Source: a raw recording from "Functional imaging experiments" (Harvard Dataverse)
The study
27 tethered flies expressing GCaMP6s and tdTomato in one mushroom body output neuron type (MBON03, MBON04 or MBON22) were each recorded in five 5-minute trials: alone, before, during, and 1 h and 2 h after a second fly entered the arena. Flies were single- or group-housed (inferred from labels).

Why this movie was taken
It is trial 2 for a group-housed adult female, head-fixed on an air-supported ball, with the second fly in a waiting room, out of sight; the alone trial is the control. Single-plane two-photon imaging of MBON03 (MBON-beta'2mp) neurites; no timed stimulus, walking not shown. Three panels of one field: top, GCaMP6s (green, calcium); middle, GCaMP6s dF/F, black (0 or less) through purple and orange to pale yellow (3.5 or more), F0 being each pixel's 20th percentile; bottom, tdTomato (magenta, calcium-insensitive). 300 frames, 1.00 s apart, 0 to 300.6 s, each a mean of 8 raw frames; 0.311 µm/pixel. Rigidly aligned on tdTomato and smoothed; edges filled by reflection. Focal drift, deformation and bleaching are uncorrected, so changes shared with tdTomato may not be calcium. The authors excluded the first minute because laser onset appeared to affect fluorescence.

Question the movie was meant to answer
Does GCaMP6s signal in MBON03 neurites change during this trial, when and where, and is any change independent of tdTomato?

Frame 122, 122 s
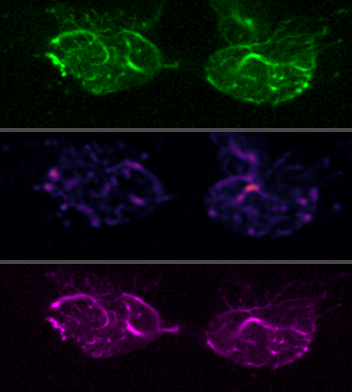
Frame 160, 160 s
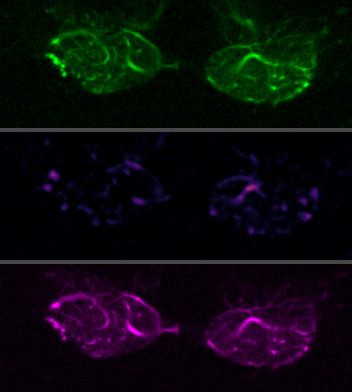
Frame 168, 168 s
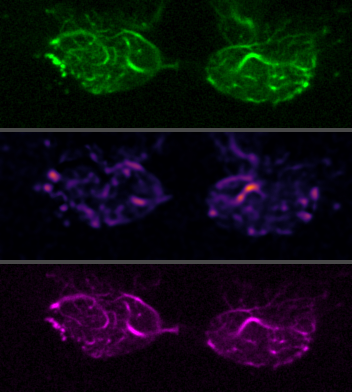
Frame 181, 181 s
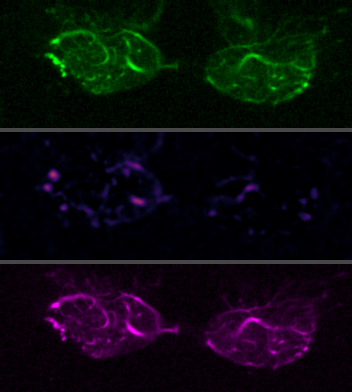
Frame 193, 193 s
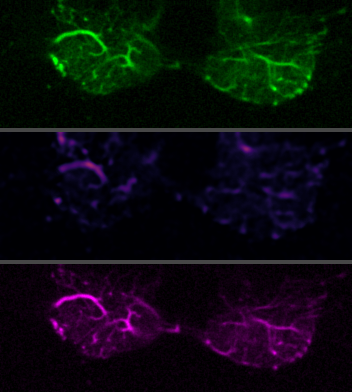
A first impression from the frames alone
The two MBON03 cells peak about 6 s apart within one bilateral calcium event. Frames: the opposite mesh peaks near 169 s and is fading by 172 s. The arbor with lateral varicosities holds a plateau and peaks at 174-175 s, while mesh tdTomato keeps nearly the same pattern. The earlier 42-53 s event ended in the other order, with the opposite mesh outlasting its partner. Known: there is one MBON03 per hemisphere, and GCaMP6s decays over about a second or a few, so a 6 s lag is too long for indicator kinetics or direct synaptic relay. Inference: each cell's activity has a side-specific part, from Kenyon cells, local dopamine or inhibition, added to shared drive. The event begins with a small brain shift at 164-165 s, but its later, staggered half does not.

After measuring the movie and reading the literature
Twin memory neurons sometimes peak seconds apart
In one fly, the left and right copies of a memory-centre output neuron usually became active together, but in one episode one side kept rising for about five seconds after the other had begun to fade, and the red structural marker does not explain the difference.

What could not be tested comes first: one fly, one plane, no treadmill alignment, no volume. The cause of the stagger is therefore open.

MBON03 has one cell per hemisphere, each with its dendrite in the opposite beta'2mp compartment (PMC4273437). If only MBON03 is labelled, the two meshes report mainly two different cells.

The reader's observation holds. In GCaMP6s/tdTomato, the image-right mesh peaks at frame 169 and declines; the image-left mesh holds a plateau at 168-171, rises again and peaks at 173-175 while the right falls. The offset is 4-6 s by peaks but 2.6 s by centroid. The swing of 0.26 log units is far above the frame noise of 0.007. The earlier event ended in the reverse order, in the minute the authors excluded.

Focus is the main danger. Red and green left-right differences covary (r 0.63), and right tdTomato falls 7% during the stagger. But left green rises while left red is flat. Red shape does not predict the ratio difference (cross-validated R2 -0.24 here, at most 0.05 elsewhere), although the method recovers a known focus effect (0.97). Across five trials, 36 of 36 left-right excursions lasting at least 3 s were not reproduced by frames with matching tdTomato. That matching is a weaker test for fast small shifts (control R2 0.46 detrended). Averaging eight raw frames per second cannot create the offset.

The interpretation needs narrowing. Across trials the arbors correlate at 0.63-0.81, with whole-second lag zero in 5 of 5. Of 46 paired peaks, 33 lie within 1 s and 9 are at least 4 s apart, against 1 of 223 within-arbor pairs. So there is shared drive plus a side-specific part. The single 5 s offset is better read as a shared event with an extra one-sided phase, drawn from the tail of a common fluctuation (1.7% of 6-s swings here), than as a delay. One count speaks against pure independence: the left is later in 21 of 27 unequal pairs (p 0.006), less clearly in green alone (21 of 34). A mean right lead of 0.0-0.3 s is possible. Indicator kinetics cannot explain a second rise. Kenyon cells, dopamine, inhibition and movement are all untested as sources.

The nearest opened paper, in larvae, shows that left and right MBONs can differ with odour side and bias turning (PMC12889419). What remains new is ongoing, seconds-long side-specific activity in adult MBON03, in one fly. The source paper was not found. This is a sound observation of moderate interest, best checked next against treadmill turning.

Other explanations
1. Tilt, focus or single-plane sampling (about 8%). For: tdTomato L-R covaries with the ratio difference (r 0.63 here, 0.31-0.47 in the others); R red falls 7% during the stagger; in-sample red-shape R2 is 0.07-0.26. Against: cross-validated R2 is -0.24 here and at most 0.05 elsewhere, with a positive control at 0.97; matched frames fail 36 of 36 times. Red follows green with a slope of 0.11-0.20, same sign, as slight bleed-through might give (inference). A brightness-only change needs a volume to exclude.
2. Different GCaMP clearance in the two cells (about 2%) for the main event. Against: L rises again while R falls, and the 43-56 s event reverses. It could contribute to the small average R lead.
3. Relay or consistent lead from R to L (about 5%). For: L later in 21 of 27 unequal pairs. Against: whole-second lag zero in 5 of 5; 33 of 46 pairs within 1 s; -0.03 s mean lag in this movie.
4. Other labelled cells such as MBON-01 or MBON-04 (about 5%); reporters can label them together, driver unverified. Against: each mesh moves as one (medial/lateral r 0.92-0.97).
5. Selection: the event was picked post hoc; 1.7% of 6-s L-R swings in this movie and 0-2.1% in others are as large. It is the tail of a common fluctuation.

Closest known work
Nearest: PMC12889419 (opened; published version PMC13537232 not opened). Larva: Kenyon-cell odour responses almost entirely ipsilateral, modulatory neurons symmetric, MBONs from lateralised to symmetric; one-sided activation of MBON-m1 or MBON-a1 biases turning. Same: left and right homologous MBONs can carry different signals. Left as new: adult, MBON03, no timed stimulus, seconds-long ongoing differences, in one fly.
PMC4273437 (opened, passages): adult anatomy of MBON-beta'2mp; no activity.
PMC4416108 (opened, passages): adult imaging of M4/6 neurons; hemispheres separately evaluated where possible and treated as independent n; no side-to-side timing in the passages.
PMC9213513 (opened, passages): adult odour-evoked imaging; no left-right comparison in the passages.
PMC12279373 (abstract only): fly steering neurons; a lead for a turning explanation.

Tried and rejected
- A fixed 5-6 s lag: best whole-second lag is 0 in 5 of 5 trials; only windows starting at 150-162 s here gave 2-3 s.
- No directional bias at all: also rejected; L is later in 21 of 27 unequal pairs in the ratio, not clearly so in green alone.
- Focus or tilt: regression and matched frames, each with a positive control. The matched-frame control is strong raw (R2 0.98) but moderate detrended (R2 0.46), so this test is weaker for small fast shifts.
- Noise and peak-picking: within-arbor controls; prominence thresholds 0.08-0.15, green only and bleed-corrected ratios keep 6-8 L-late offsets of at least 4 s.
- Pairs at -7 and -10 s are probably mispaired events; they are in the 9 of 46.
- Averaging: 8 raw frames per 1 s cannot make a 4-6 s offset; smoothing, 8-bit scaling and gamma apply equally to both arbors (inference). Single-plane sampling could in principle, see rival 1.
- Failed scripts: checks.

